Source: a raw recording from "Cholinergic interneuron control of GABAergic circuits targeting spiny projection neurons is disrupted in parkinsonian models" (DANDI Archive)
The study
Cholinergic interneurons release acetylcholine in the striatum, where it acts on GABAergic interneurons that regulate spiny projection neurons. The authors compare this circuit in healthy mice and mouse models of Parkinson's disease.

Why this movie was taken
It is one of many repeated trials made to measure electrically evoked acetylcholine release in control and model mice. This is a control male C57BL/6 mouse (mouse 3, slice 1, field 4, trial 3), in a live 280 µm sagittal slice under two-photon imaging at 920 nm. The membrane sensor GRAB-ACh3.0 brightens on binding extracellular acetylcholine. Left: fluorescence, fixed contrast. Right: dF/F against the 3 s before the pulse, black -20% to white +150%. The disc is 50 µm across, at 0.13 µm per displayed pixel; the corners and central dot are unscanned. The 210 frames run from 0 to 10.74 s, about 51 ms apart. One electrical pulse is logged at 4.95 s, from a bipolar electrode outside the field. Three-frame smoothing blurs timing slightly, and spatial smoothing, stronger on the right, blurs fine detail. Flicker is photon noise; motion and bleaching are uncorrected. No label identifies structures, and any drug in this trial is not stated in the text supplied.

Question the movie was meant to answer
Does the sensor signal change around a single pulse, and if so when, where, by how much and for how long?

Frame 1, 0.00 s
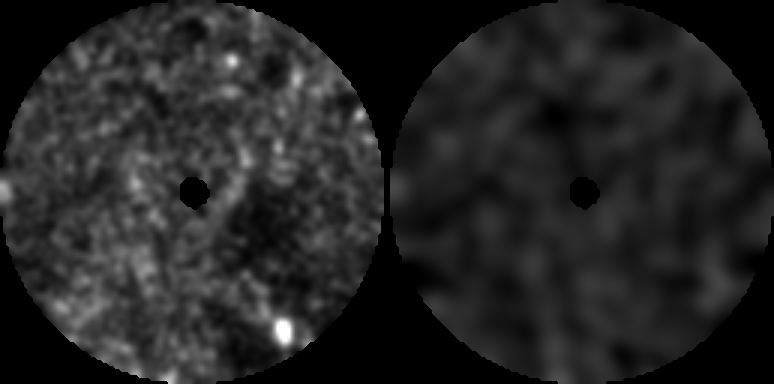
Striatal neuropil is at rest here, about five seconds before a pulse tests how much acetylcholine its cholinergic axons release. From other work, cholinergic interneurons are only a few percent of striatal neurons, but they fire spontaneously and their dense axons reach nearly all the surrounding tissue. The acetylcholine they release excites GABAergic interneurons through nicotinic receptors and modulates spiny projection neurons through muscarinic ones, until acetylcholinesterase breaks it down. GRAB-ACh3.0, built on a muscarinic M3 receptor, reports transmitter reaching the membranes that carry it, not axonal firing itself.

The sensor outlines a fine, granular meshwork, as expected from tightly packed membranes of dendrites, axons and perhaps glia. The dim patch beside the centre, roughly 10 µm across, is probably a cell body whose interior lacks membrane sensor; smaller dark gaps could be unlabelled processes or vessels. The intense spot near the edge may be sensor aggregate or autofluorescence.

The dF/F map stays near zero, its faint mottling consistent with photon noise, so no release event stands out. That does not mean acetylcholine is absent: a steady tonic level would be absorbed into the baseline. The pulse should show whether synchronous axonal release can rise above it.

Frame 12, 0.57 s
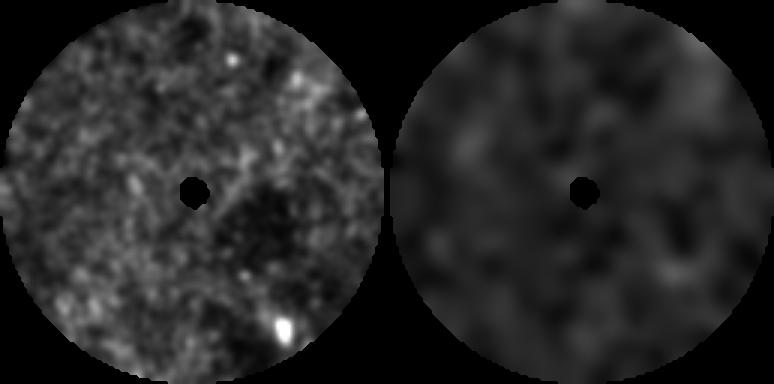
The neuropil is still close to rest, but the end of this half second may hold the start of a small spontaneous acetylcholine release. For most of the interval, the GRAB-ACh3.0 signal shifts from place to place without any patch persisting, so sensor occupancy stays near its baseline.

From about 0.46 s, the neuropil near the edge on the far side from the bright spot brightens over three successive views, reaching roughly 20% above baseline across several micrometres by 0.57 s. A second patch, about 30 µm away beyond the centre, brightens in the latest view too. A spontaneously firing cholinergic axon could produce local rises like these, and two branches or two axons could act together. Successive views share scans, however, so the build-up is not yet proof. It should count as release only if it persists and then decays.

Light and dark patches also lie side by side around the presumed cell body; the cell body and the intense spot keep their places, so photon noise is likelier there than a tissue shift.

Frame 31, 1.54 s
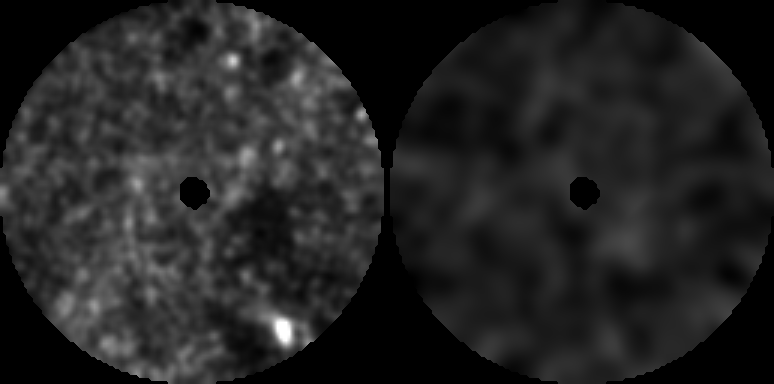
A small spontaneous release of acetylcholine probably occurs near the start of this second, and the neuropil then returns to rest. The GRAB-ACh3.0 rise near the edge keeps growing to roughly 25-30% above baseline at 0.62-0.67 s over a patch about 10 µm long, then fades and is gone by about 0.87 s. It persists and decays over about 0.2 s, and the tissue does not move, so it meets the test for an event better than noise does. The second patch, about 30 µm away, peaks at the same time, as expected if one spontaneously firing cholinergic interneuron supplied both places, though two axons could coincide. In striatal slices, activating a single cholinergic interneuron is enough to give an acetylcholine signal with this sensor (PMC10611775).

The newest faint patch lies over the presumed cell body and its border. Little sensor signal is present there at baseline, so a few extra photons make a large fractional change, and noise is the likelier cause.

The overall level sinks by about 2% during this interval, probably slow bleaching, although a slight fall in tonic acetylcholine would look the same.

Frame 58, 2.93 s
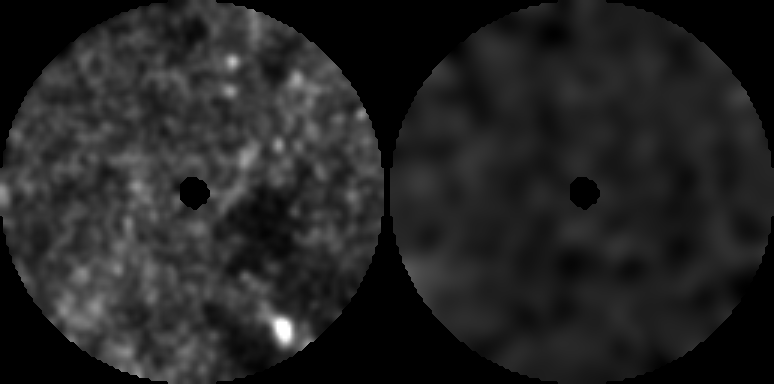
The striatal neuropil is still at rest, with no acetylcholine release that stands out from noise. The faint GRAB-ACh3.0 patch over the presumed cell body is gone by 1.75 s, which supports the noise reading, and later patches, including a weak one at the neuropil's edge at 2.93 s, do not hold their place from one view to the next. From about 1.95 s these frames belong to the dF/F baseline itself, so an average near zero is expected and only local departures would be informative.

Cholinergic axons may still be releasing transmitter tonically, but no local burst is large or lasting enough to see here.

A thin, short strand beside the presumed cell body recurs in several views, so it is probably a sensor-bearing process, perhaps a dendrite. The intense spot also has a faint tail, so it could be part of a labelled process rather than an isolated aggregate.

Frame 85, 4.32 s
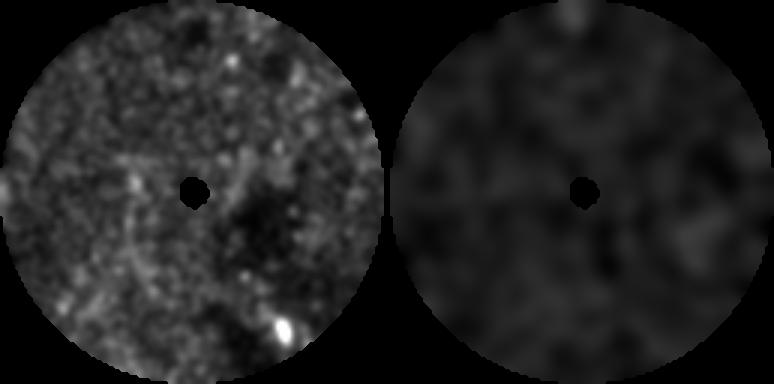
The striatal neuropil is mostly at rest about 0.6 s before the pulse, with at most a weak hint of spontaneous acetylcholine release. Around 3.03-3.08 s, GRAB-ACh3.0 rises by roughly 15% in a patch of neuropil on the far side of the centre from the presumed cell body and fades within about 0.2 s. It lies close to one of the places that brightened at 0.6 s, so a cholinergic axon there may have released again, but the rise is too small to be sure. The newest brightening, several micrometres wide beside the presumed cell body, is absent at 4.11 s and reaches only about 20% at 4.32 s. It would have to persist to count as release.

Scattered axons firing out of step, with acetylcholine cleared quickly, may bind too little sensor to lift the whole field. A synchronous volley could do so by recruiting many release sites together.

The intense spot and the strand beside the cell body stay in place, so the tissue has not visibly drifted. The overall level has sunk to about 2% below baseline, probably from slow bleaching. A pulse response should be judged against local fluctuations of roughly 20%.

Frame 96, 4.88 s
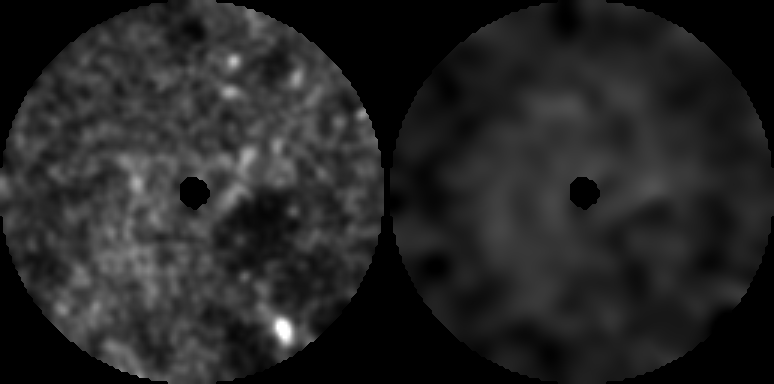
The neuropil stays at rest until about 4.83 s, then shows what is probably the leading edge of evoked acetylcholine release. At 4.88 s, GRAB-ACh3.0 rises to roughly 10-25% above baseline across much of the central neuropil, averaging about 15%. Single patches have reached this level before, but no earlier rise has been this broad. The patch beside the presumed cell body at 4.32 s has gone by 4.52 s, so it fails the persistence test.

The rise seems to precede the 4.95 s pulse, but smoothing mixes in the next scan, which spans the pulse. Anticipatory release is therefore unlikely. The outer neuropil stays near baseline; if the scan spirals inward, the centre was simply sampled later, so this pattern need not mean release spreads from the centre.

A pulse would probably make many cholinergic axons release together, filling the extracellular space faster than it is cleared. The presumed cell body brightens less, as it would if much of the light from it does not come from responsive sensor. The next scans must confirm a sustained rise.

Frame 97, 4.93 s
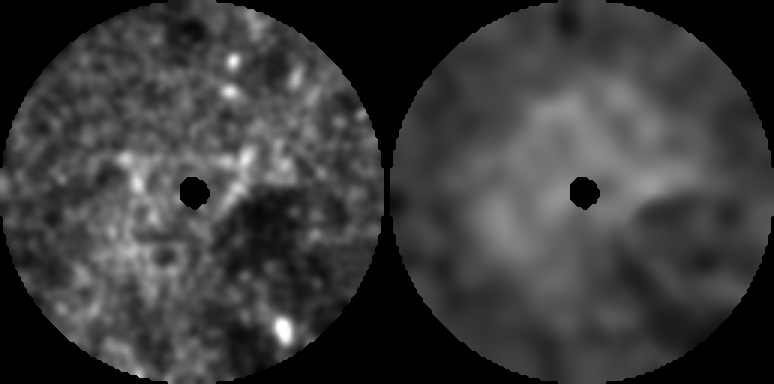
Evoked acetylcholine release is now clear: GRAB-ACh3.0 climbs from about 15% to roughly 45-70% above baseline across the central neuropil within one scan, well beyond the earlier 20% fluctuations. The pulse has most likely fired many cholinergic axons almost together, either directly or through other stimulated fibres, so transmitter outpaces clearance and binds sensor over tens of micrometres.

The outer neuropil has also begun to rise, to about 10-25%. Its lag fits an inward scan: smoothing over three scans would give the edge fewer post-pulse samples than the centre. If so, the edge should catch up almost at once; a lasting difference would point to uneven release.

The presumed cell body stays much dimmer, near 20%, with a sharp border against the bright neuropil. Sparse membrane sensor makes it dark, but a weak fractional rise also needs background light that does not respond, or less acetylcholine reaching it. The brighter patches, including one along that border, may mark denser release sites, but noise could still shape them.

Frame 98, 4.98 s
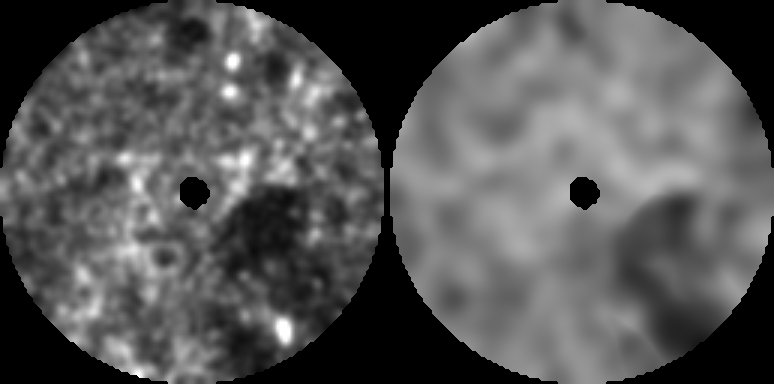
Evoked acetylcholine release now engages nearly the whole neuropil, with GRAB-ACh3.0 at roughly 50-90% above baseline and a mean just under 70%. The outer neuropil jumps from about 18% to 63% within one scan, approaching the central level near 80%. That rapid catch-up supports the earlier reading that scan order and smoothing created the centre-first pattern, so it gives no evidence of a wave. Dense cholinergic axons releasing together, with acetylcholine spreading over short distances between sites, could fill a field this size. The centre gains less than in the previous step, so its rise may be slowing, but the peak is not yet established.

The presumed cell body remains mostly near 20-45%, its border now sharper against the responding neuropil. A second weak region coincides with the intense spot, which favours aggregate or autofluorescence that cannot respond to acetylcholine over a responsive labelled process; saturated sensor is less likely. The neuropil itself is patchy, but this view shares scans with the last, so the patches cannot yet be called release sites.

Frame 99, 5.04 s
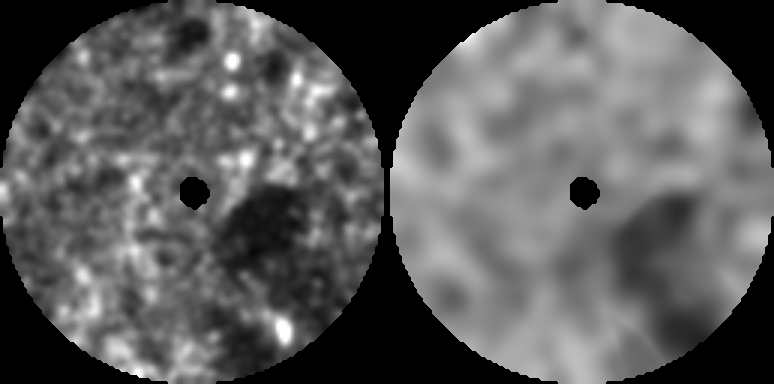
Evoked acetylcholine release is reaching its peak, with sensor binding and loss close to balance. GRAB-ACh3.0 averages about 76% above baseline across the neuropil. The outer neuropil gains to about 80%, while the central neuropil slips from about 80% to 70%. Every scan contributing to this view now falls after the pulse, so the outer lag is gone. If the scan runs inward, the centre is also sampled later within each scan, so it would show the start of decay first. This again argues against a lasting centre-first release pattern.

The central dip is small but covers a broad area, which photon noise rarely moves together, so decay has probably begun there. After a single synchronous volley, diffusion and acetylcholinesterase probably lower free transmitter quickly, while occupied sensor releases it more slowly, so the signal may outlast the acetylcholine.

The presumed cell body and intense spot still respond weakly. Several dim neuropil patches recur, but consecutive views share scans through smoothing, so they do not yet mark sites of low release.

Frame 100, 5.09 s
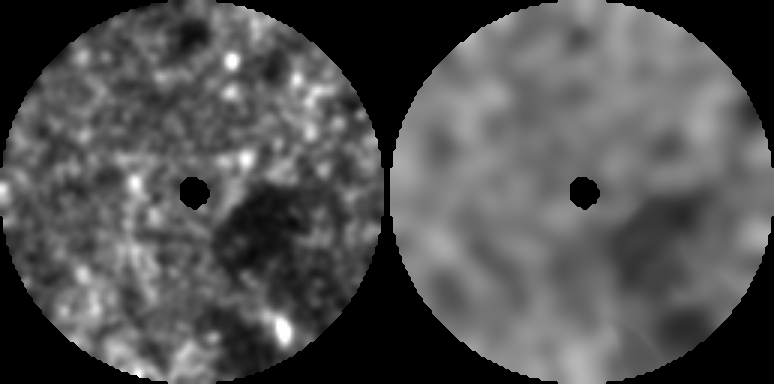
Evoked acetylcholine release has passed its peak, and loss of transmitter from the sensor now outpaces new binding. GRAB-ACh3.0 falls from about 76% to 63% above baseline on average, and both the central neuropil, from about 70% to 58%, and the outer neuropil, from about 80% to 66%, take part. A drop this broad within one scan is too abrupt for bleaching. The peak therefore came within about 0.1 s of the pulse, as expected if one brief volley released the transmitter and release did not continue.

Diffusion away from release sites and breakdown by acetylcholinesterase probably both lower free acetylcholine, letting occupied sensor unbind. One model of striatal acetylcholine gives diffusion the larger part in the first moments (PMC8878708), so this early fall cannot by itself show the enzyme at work.

The presumed cell body and the intense spot remain weakly responsive. A small dim patch just beyond the cell body's border deepens; it could be a poorly responding process, but shared scans and noise leave this uncertain.

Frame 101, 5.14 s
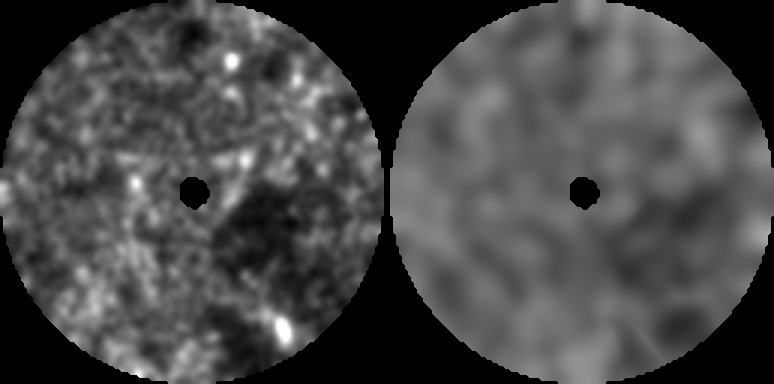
Acetylcholine continues to clear across the whole neuropil, with no sign of a second release. GRAB-ACh3.0 falls from about 63% to 49% above baseline, in the centre and outer neuropil alike, so the response has lost a little over a third of its peak in about 0.1 s. Loss at a similar pace everywhere fits acetylcholinesterase acting throughout the tissue, whereas diffusion out of such a broad release zone would probably be slower. In other striatal slices, inhibiting the enzyme lengthened the decay and tripled the area of these signals (PMC13449880), so this fast decay argues against strong inhibition here. Sensor unbinding means free acetylcholine may have fallen even faster.

The presumed cell body barely changes, near 20-30%, and its border softens because the surrounding neuropil is dimming towards it. The intense spot also stays weak. A curved, brighter band in the outer neuropil survives while its surroundings fade. The neuropil's bright and dim patches resemble those at 4.98 s, though the two views share no scans, so part of this unevenness is real: release density, or the fraction of responsive sensor, differs over several micrometres.

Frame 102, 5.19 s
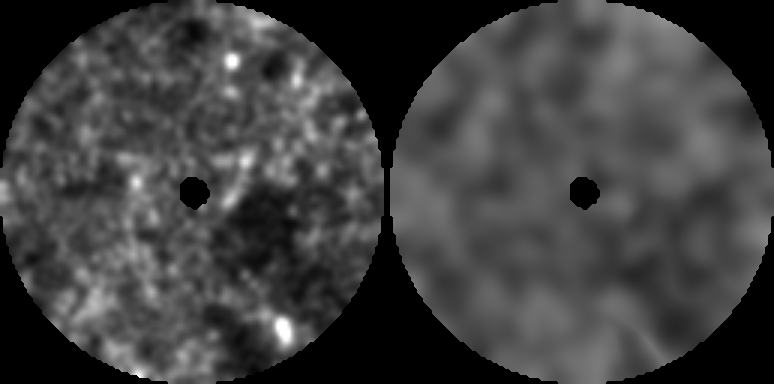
Acetylcholine is still being cleared, but the loss per scan is getting smaller as less sensor remains occupied. GRAB-ACh3.0 falls from about 49% to 38% above baseline on average, after the larger drops of the previous two scans. Each step removes a roughly similar fraction of what is left, as expected for decay towards baseline with a time constant near 0.2 s. By now the pace may be set more by acetylcholine leaving the sensor than by acetylcholinesterase destroying free transmitter, but this trace cannot separate the two.

The curved brighter band in the outer neuropil dims with its surroundings and breaks into separate patches, so it is not a zone where release goes on. The broader pattern of bright and dim patches still resembles the peak at 5.04 s, which shares no scans with this view. Some places therefore responded more than others and are decaying together, although noise reshapes their outlines.

The presumed cell body stays near 20%, so its contrast with the neuropil keeps shrinking. Nothing suggests a second volley.

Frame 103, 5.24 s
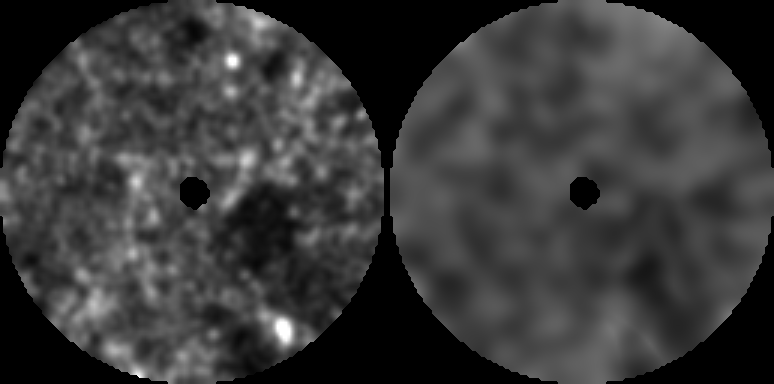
Acetylcholine is still leaving the sensor across the field, and the response is now a tail of about two-fifths of its peak. GRAB-ACh3.0 falls from about 38% to 29% above baseline on average, about 0.3 s after the pulse. This is close to the loss expected from a time constant near 0.2 s, so neither a second volley nor a slow plateau of release is evident. Cholinergic axons may have resumed spontaneous firing or paused, but a signal this small cannot show which.

The outer neuropil where the curved band lay keeps fading and fragmenting, and other parts of the edge are now as bright or brighter. The overall pattern of patches still partly matches the peak, so uneven responsiveness persists beneath the noise. The presumed cell body dims to about 15%, and its contrast is largely lost among patches of similar strength. Single patches are hard to trust at this level, but the field-wide elevation still shows that sensor occupancy has not returned to baseline.

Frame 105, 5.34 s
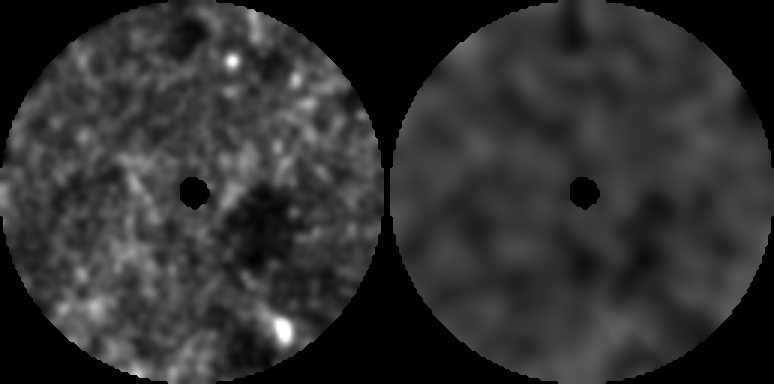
Acetylcholine has nearly left the sensor about 0.4 s after the pulse, and the neuropil is approaching its resting state. GRAB-ACh3.0 falls steadily from about 20-35% to 10-25% above baseline, roughly a fifth of its peak, with no rebound. This 0.1 s loss still fits a time constant near 0.2 s, so the tail is probably transmitter unbinding from sensor after acetylcholinesterase has removed most of the free pool. The nicotinic and muscarinic receptors nearby therefore probably saw a pulse shorter than this trace.

The presumed cell body is now mostly near baseline, and a sensor-poor gap at the tissue edge dips to zero or slightly below. With so little sensor there, noise explains that better than acetylcholine falling below its tonic level. A patch of outer neuropil beyond the cell body stays near 25-30%, but it is within the usual fluctuations and is not evidence of lingering release.

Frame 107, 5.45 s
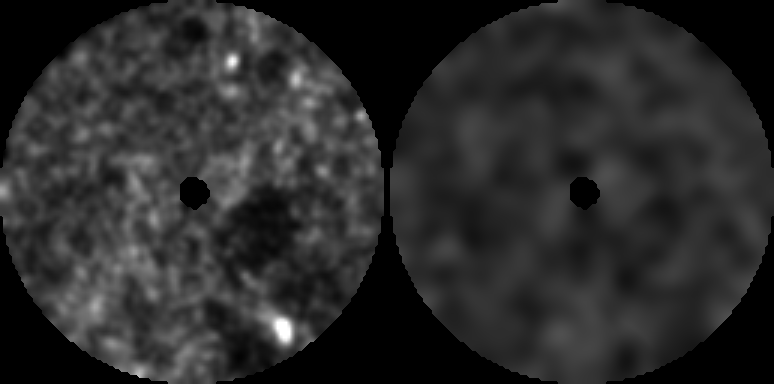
The last acetylcholine bound to sensor is leaving, and the neuropil is almost back at rest 0.5 s after the pulse. GRAB-ACh3.0 slips from about 10-25% to roughly 5-15% above baseline, close to what a time constant near 0.2 s predicts. The loss is shared across centre and edge, so no part of the field appears to hold a lasting pool of transmitter. A slight field-wide elevation remains, probably slow unbinding, although a little continuing release from spontaneously active cholinergic axons would look the same.

The outer patch beyond the presumed cell body fades with its surroundings, and the sensor-poor gap at the edge returns to their level, which supports reading both as noise. The presumed cell body no longer stands out in dF/F, yet stays dark in raw fluorescence: its sparse sensor is a stable feature, and only the neuropil's response made it stand out.

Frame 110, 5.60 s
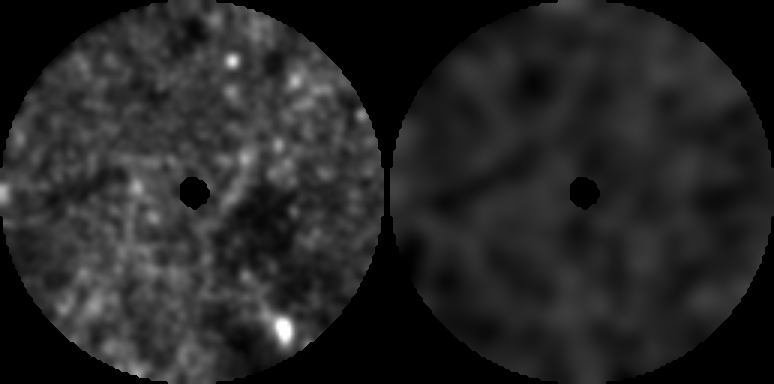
The neuropil is effectively back at rest about 0.65 s after the pulse, with most of the evoked acetylcholine gone from the sensor. GRAB-ACh3.0 slips from about 5-15% to roughly 0-10% above baseline across centre and edge, as expected from the tail of a decay with a time constant near 0.2 s. Any remaining elevation is too small to separate slow unbinding from tonic release.

A thin dark streak in the outer neuropil, on the far side of the centre from the presumed cell body, dips slightly below baseline at 5.55 and 5.60 s and overlies an elongated dark gap in raw fluorescence. The strand beside the cell body also looks a little sharper. A slight change in focus could do both, though these two views share scans, so noise remains possible. A real pause in cholinergic firing should lower tonic acetylcholine more broadly than along one narrow line, so this dip is not good evidence for one.

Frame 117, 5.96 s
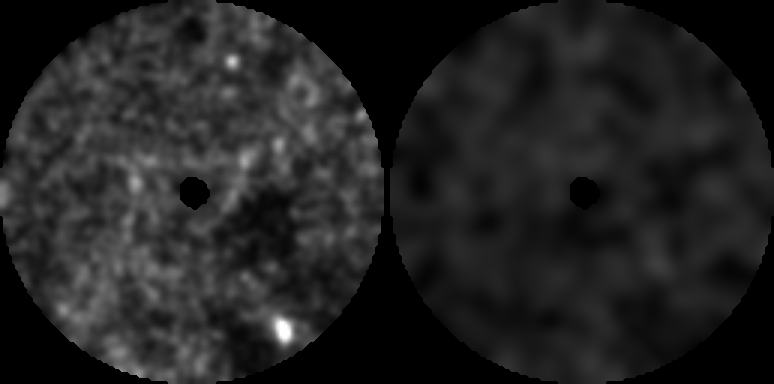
The neuropil has returned to rest about 1 s after the pulse, so the evoked acetylcholine transient is over within the limits of this recording. GRAB-ACh3.0 drifts from roughly 0-10% above baseline to within a few percent of it, in the centre and outer neuropil alike, and no patch holds its place as a renewed release site would.

There is no field-wide dip below baseline either. From other work, cholinergic interneurons can pause their spontaneous firing after strong activation, which should lower tonic acetylcholine broadly. Its absence here does not exclude a pause: if tonic levels occupy little sensor, losing them would barely change the signal.

The dark streak in the outer neuropil breaks up by 5.65-5.70 s, and the gap beneath it also becomes less distinct, so noise or a slight focus change explains it better than a local loss of acetylcholine. The strand beside the presumed cell body is clearest near 5.70 s and then softens, without a matching lasting dF/F change.

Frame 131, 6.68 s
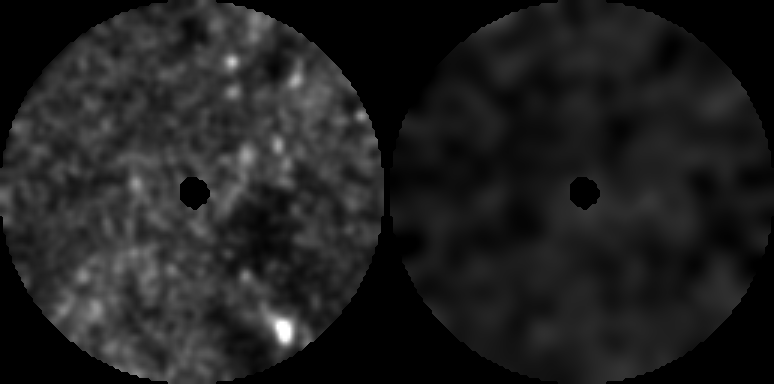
The striatal neuropil stays at rest from about 1 to 1.7 s after the pulse, with no delayed or rebound release of acetylcholine. GRAB-ACh3.0 averages from about 0 to 3% below baseline. A dark patch in the outer neuropil beyond the presumed cell body at 6.58 s has shrunk and shifted by 6.68 s, so it behaves like noise rather than a local loss of transmitter. From other work, cholinergic interneurons can fire a rebound burst after a pause; if any did here, it was too weak or too scattered to lift the field. The level is now slightly below that just before the pulse. A slow decline was already under way before the pulse, so bleaching is the simplest cause; a small fall in tonic acetylcholine cannot be excluded.

The intense spot's thin tail is clearer at 6.06-6.32 s, reaching toward a small bright point near the cell body. That revives the possibility of a labelled process, although the spot's weak response still suggests aggregate or autofluorescence within it.

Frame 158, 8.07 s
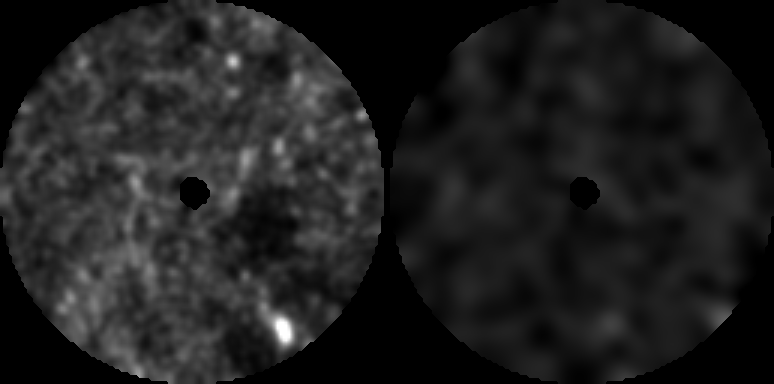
A local, probably spontaneous acetylcholine release interrupts an otherwise quiet neuropil about 2.8 to 3 s after the pulse. A rounded patch about 6 µm across, in the outer neuropil beyond the presumed cell body, starts to rise near 7.7 s. It averages about 25-30% above its usual level at 7.81-7.86 s, and has largely faded by about 8.0 s. It holds its place through about six scans, far longer than smoothing alone would carry a chance flash, and no dip of similar strength lasts as long. A cholinergic axon firing on its own is the likeliest source, though one trial without a receptor-blocked control cannot prove it. A weaker patch at the nearby edge rises to almost 20% and fades between about 7.2 and 7.5 s and may be another. An elongated patch at 6.89 s is too brief to separate from noise.

Elsewhere GRAB-ACh3.0 stays a few percent below baseline, which fits slow bleaching, so no field-wide after-release is evident.

The strand beside the cell body and the intense spot's tail recur in well-separated views, strengthening the case that both are real sensor-bearing or autofluorescent processes.

